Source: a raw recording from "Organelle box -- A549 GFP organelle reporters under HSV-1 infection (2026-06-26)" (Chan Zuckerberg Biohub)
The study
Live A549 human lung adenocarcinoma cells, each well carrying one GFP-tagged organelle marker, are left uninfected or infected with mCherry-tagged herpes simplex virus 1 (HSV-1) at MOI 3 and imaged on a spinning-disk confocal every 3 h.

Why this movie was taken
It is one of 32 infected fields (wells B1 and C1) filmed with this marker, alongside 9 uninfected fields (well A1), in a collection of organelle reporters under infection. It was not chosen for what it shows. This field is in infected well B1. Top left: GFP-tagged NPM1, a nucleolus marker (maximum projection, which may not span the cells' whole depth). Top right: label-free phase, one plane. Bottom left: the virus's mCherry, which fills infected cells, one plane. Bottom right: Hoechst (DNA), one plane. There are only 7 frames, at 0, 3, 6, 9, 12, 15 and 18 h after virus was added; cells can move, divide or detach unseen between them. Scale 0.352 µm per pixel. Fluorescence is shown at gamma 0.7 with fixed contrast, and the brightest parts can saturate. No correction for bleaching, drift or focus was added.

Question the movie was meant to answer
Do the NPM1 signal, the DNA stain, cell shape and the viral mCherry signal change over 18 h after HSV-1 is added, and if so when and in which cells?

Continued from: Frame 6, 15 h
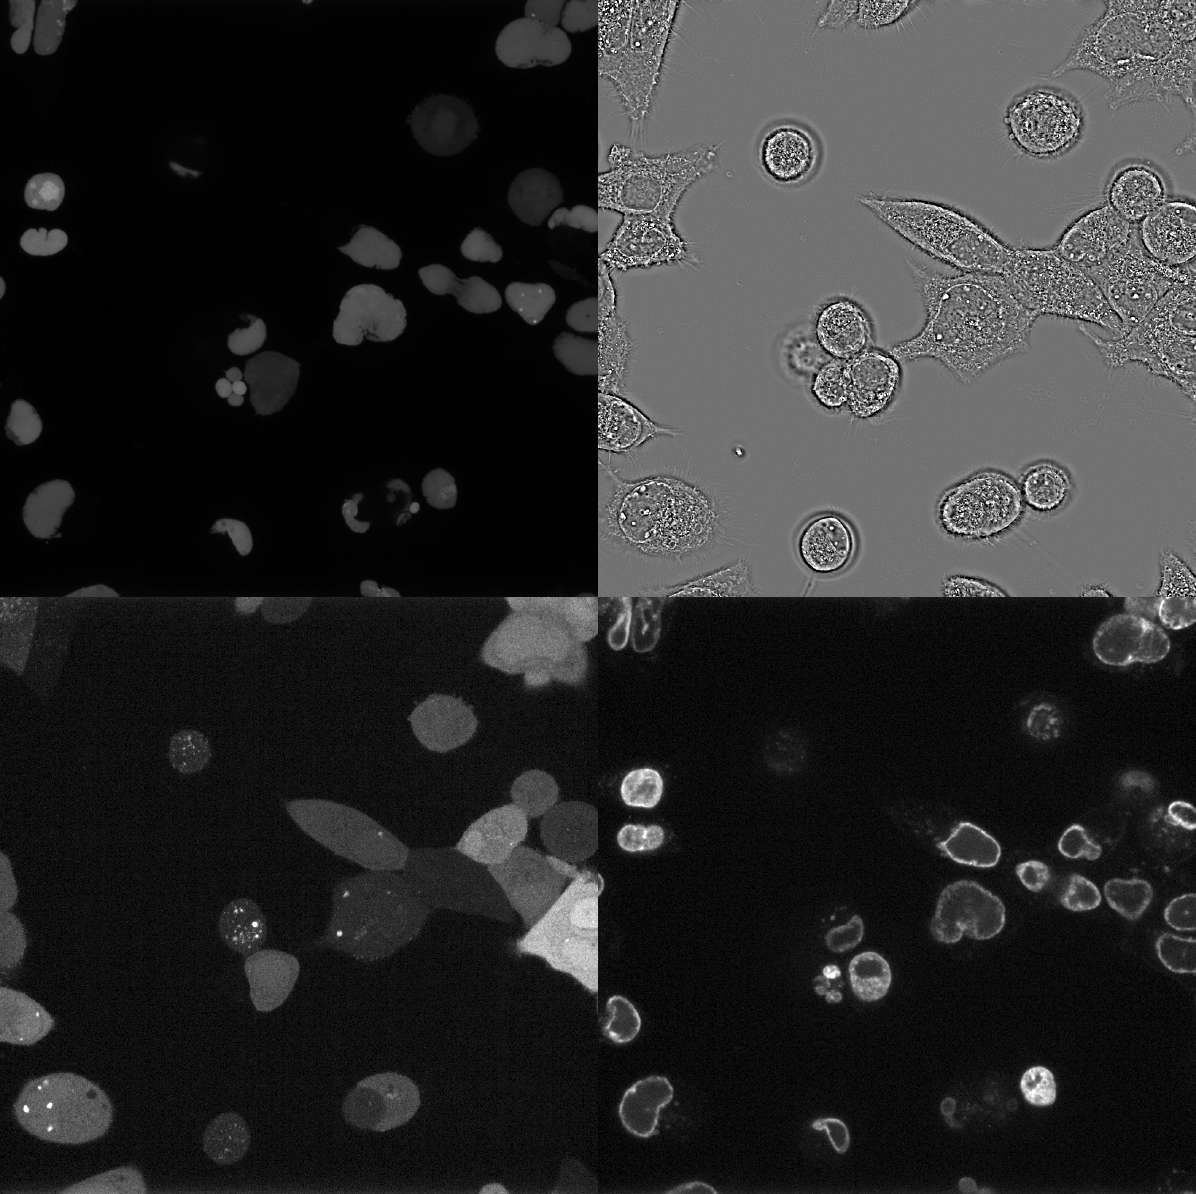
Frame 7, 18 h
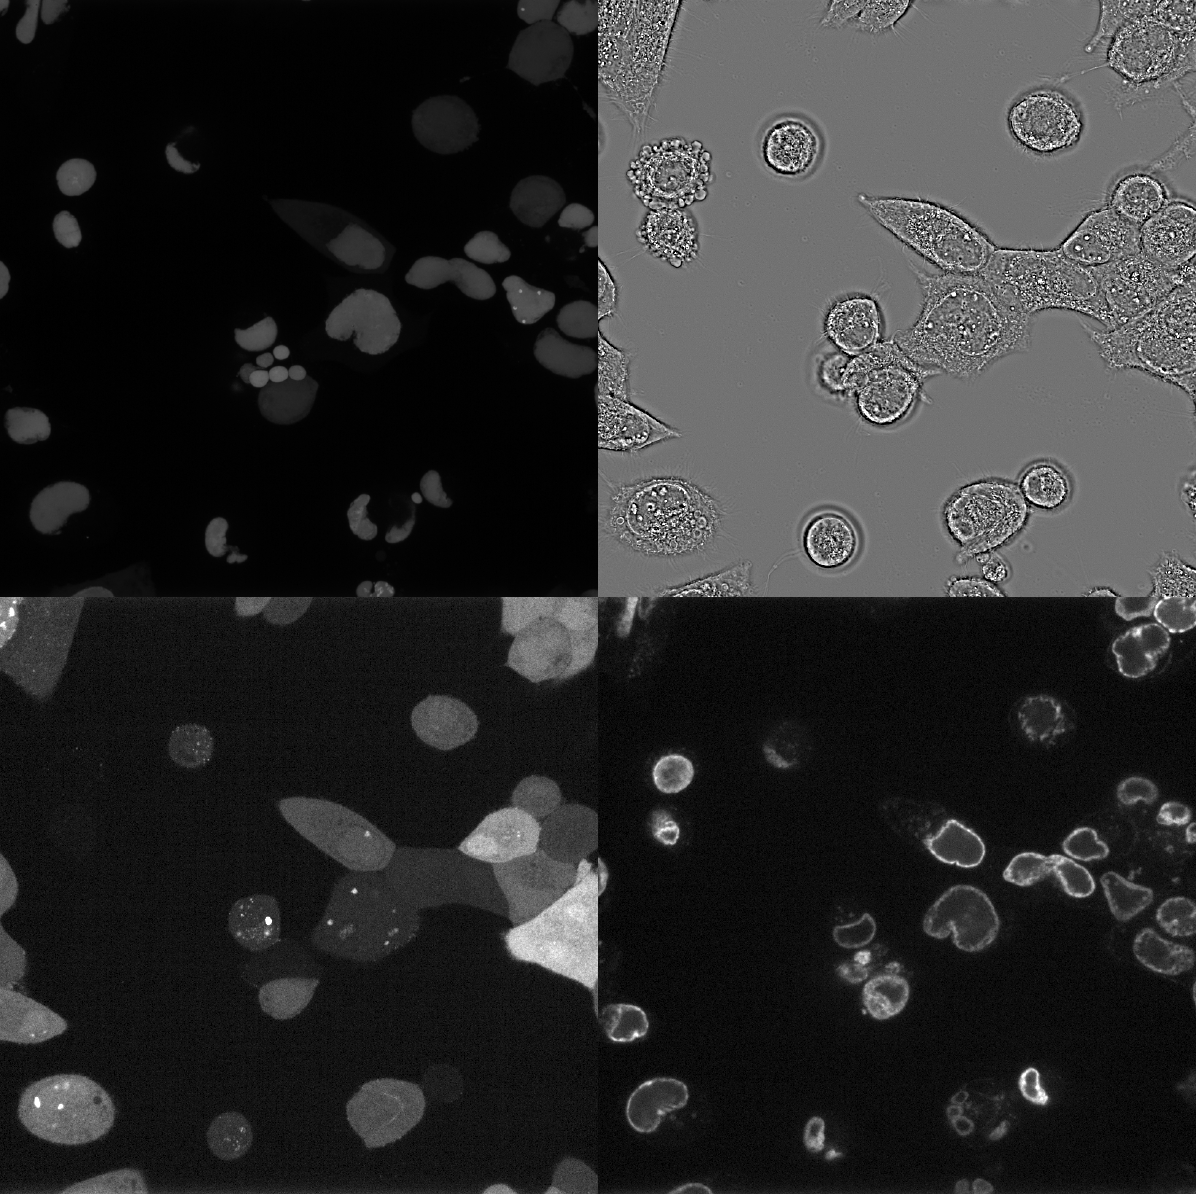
Infection is now catching the late-expressing cells, while nuclear containment weakens in more advanced ones. The elongated central cell has brighter mCherry, and NPM1 now dimly fills its cytoplasm while the nuclear signal drops by about a third, although an unbroken DNA rim still bounds its nucleus. NPM1 escape therefore needs no gross chromatin rupture; altered transport or a more permeable envelope is likely. An upper-right cell goes further: as it rounds up and its DNA becomes beaded, NPM1 that had been confined to a large nucleus now fills the cell body at a dimmer, even level.

Both lobes of the bilobed nucleus have hollowed out while mCherry remains faint, strengthening early infection over stress. The compact round cell beside the lower cluster, negative until now, follows: it gains faint mCherry, loses its NPM1 clumps, and its bright nucleus shrinks to a hollow DNA rim. The left-hand pair has rounded and blebbed again. The clump-bearing nucleus has become nearly diffuse with mCherry at the detection limit, and its partner's DNA has shrunk as faint mCherry appears there, so late infection fits best, with death by stress possible.

Near the bottom, one nucleus has shed a fragment without clearly condensing, so cell death is possible but not shown. By contrast, the cell with many NPM1 bodies seems to have respread with faint mCherry, favouring micronuclei over the apoptosis I allowed. In the lower cluster the mCherry-poor cell now nearly matches its positive neighbour across a thin bright line, so it has begun expressing the reporter itself or received it by fusing; engulfment is no longer evident.

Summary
HSV-1 takes over the nucleus, where it copies its DNA, while reporter expression follows cell by cell. At 0 h, NPM1 filled nucleoli in many cells and mCherry was absent. By 3 h the share of nuclei with clumped NPM1 had fallen from about 94% to 47%, and flat cells were retracting; uninfected fields kept nucleoli in about 90% or more of nuclei and spread until they covered about 96% of the field. mCherry then appeared in about seven cells at 6 h, a dozen at 9 h and twenty at 12 h, brightening in many cells afterward. From 6 to 18 h, DNA in infected nuclei increasingly formed a rim around a hollow interior, best explained by replication compartments displacing chromatin. Starting at 12 h, NPM1 also entered the cytoplasm of some infected cells, and by 15–18 h some DNA rims were beaded or broken. Late-expressing cells followed the same course: the bilobed nucleus had diffuse NPM1 by 6–9 h, barely detectable mCherry at 12 h, clear but faint mCherry by 15 h and two hollow lobes by 18 h. Many cells rounded, but others stayed spread, and blebbing did not track mCherry. A few nuclei shrank or fragmented late.

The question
Yes for all four readouts, with the order less certain. NPM1 clumps disperse widely by 3 h, before detectable mCherry in several cells traced by position. In the lower-left cell, the top-left nucleus and, probably, the angular and elongated central cells, the last clumps went only as mCherry appeared. mCherry first appears at 6 h and is widespread by 12 h. Hollow nuclei are suggestive at 6 h, convincing at 9 h and common in positive cells by 15–18 h. Retraction begins by 3 h: cell cover falls from 77% to 40% of the field by 12 h. The DNA change tracks infection best cell by cell. Three uninfected fields show neither sustained nucleolar loss nor retraction, and two more infected fields show both, though more slowly, so light or Hoechst alone is not the cause. The uninfected fields share one well, nucleolar contrast was already weaker here at 0 h, and 3 h gaps leave the order of events and some cell identities uncertain.

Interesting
1. NPM1 fills the elongated cell's cytoplasm at 18 h although its DNA rim looks unbroken. Altered transport, or a leaky envelope without chromatin rupture, could explain it. Uninfected cells show whole-cell NPM1 mainly around division, which this hollow interphase-like nucleus does not resemble. The escape is clear, the mechanism open. An inert nuclear reporter, a lamin marker and export inhibition would distinguish these.

2. mCherry forms bright foci from 12 h. In the lower-left cell at 15–18 h they lie within the nuclear outline given by NPM1 and DNA, where phase also shows distinct granules, favouring nuclear inclusions; lysosomes or other vesicles lying against the nucleus still fit, and foci in other cells may differ. The foci are certain, their identity is not. Z-stacks with lamin, capsid and lysosome markers would test this.

3. Three compact round cells combine dim, punctate mCherry with crescent-shaped nuclei at 15 h. The upper-left one had its crescent at 9 h, before detectable mCherry. They may be stalled in infection or stressed, with organelles or a vacuole indenting the nucleus. The association is visible but rests on few cells. Faster imaging with viability dye, membrane and early/late viral protein markers would test it.

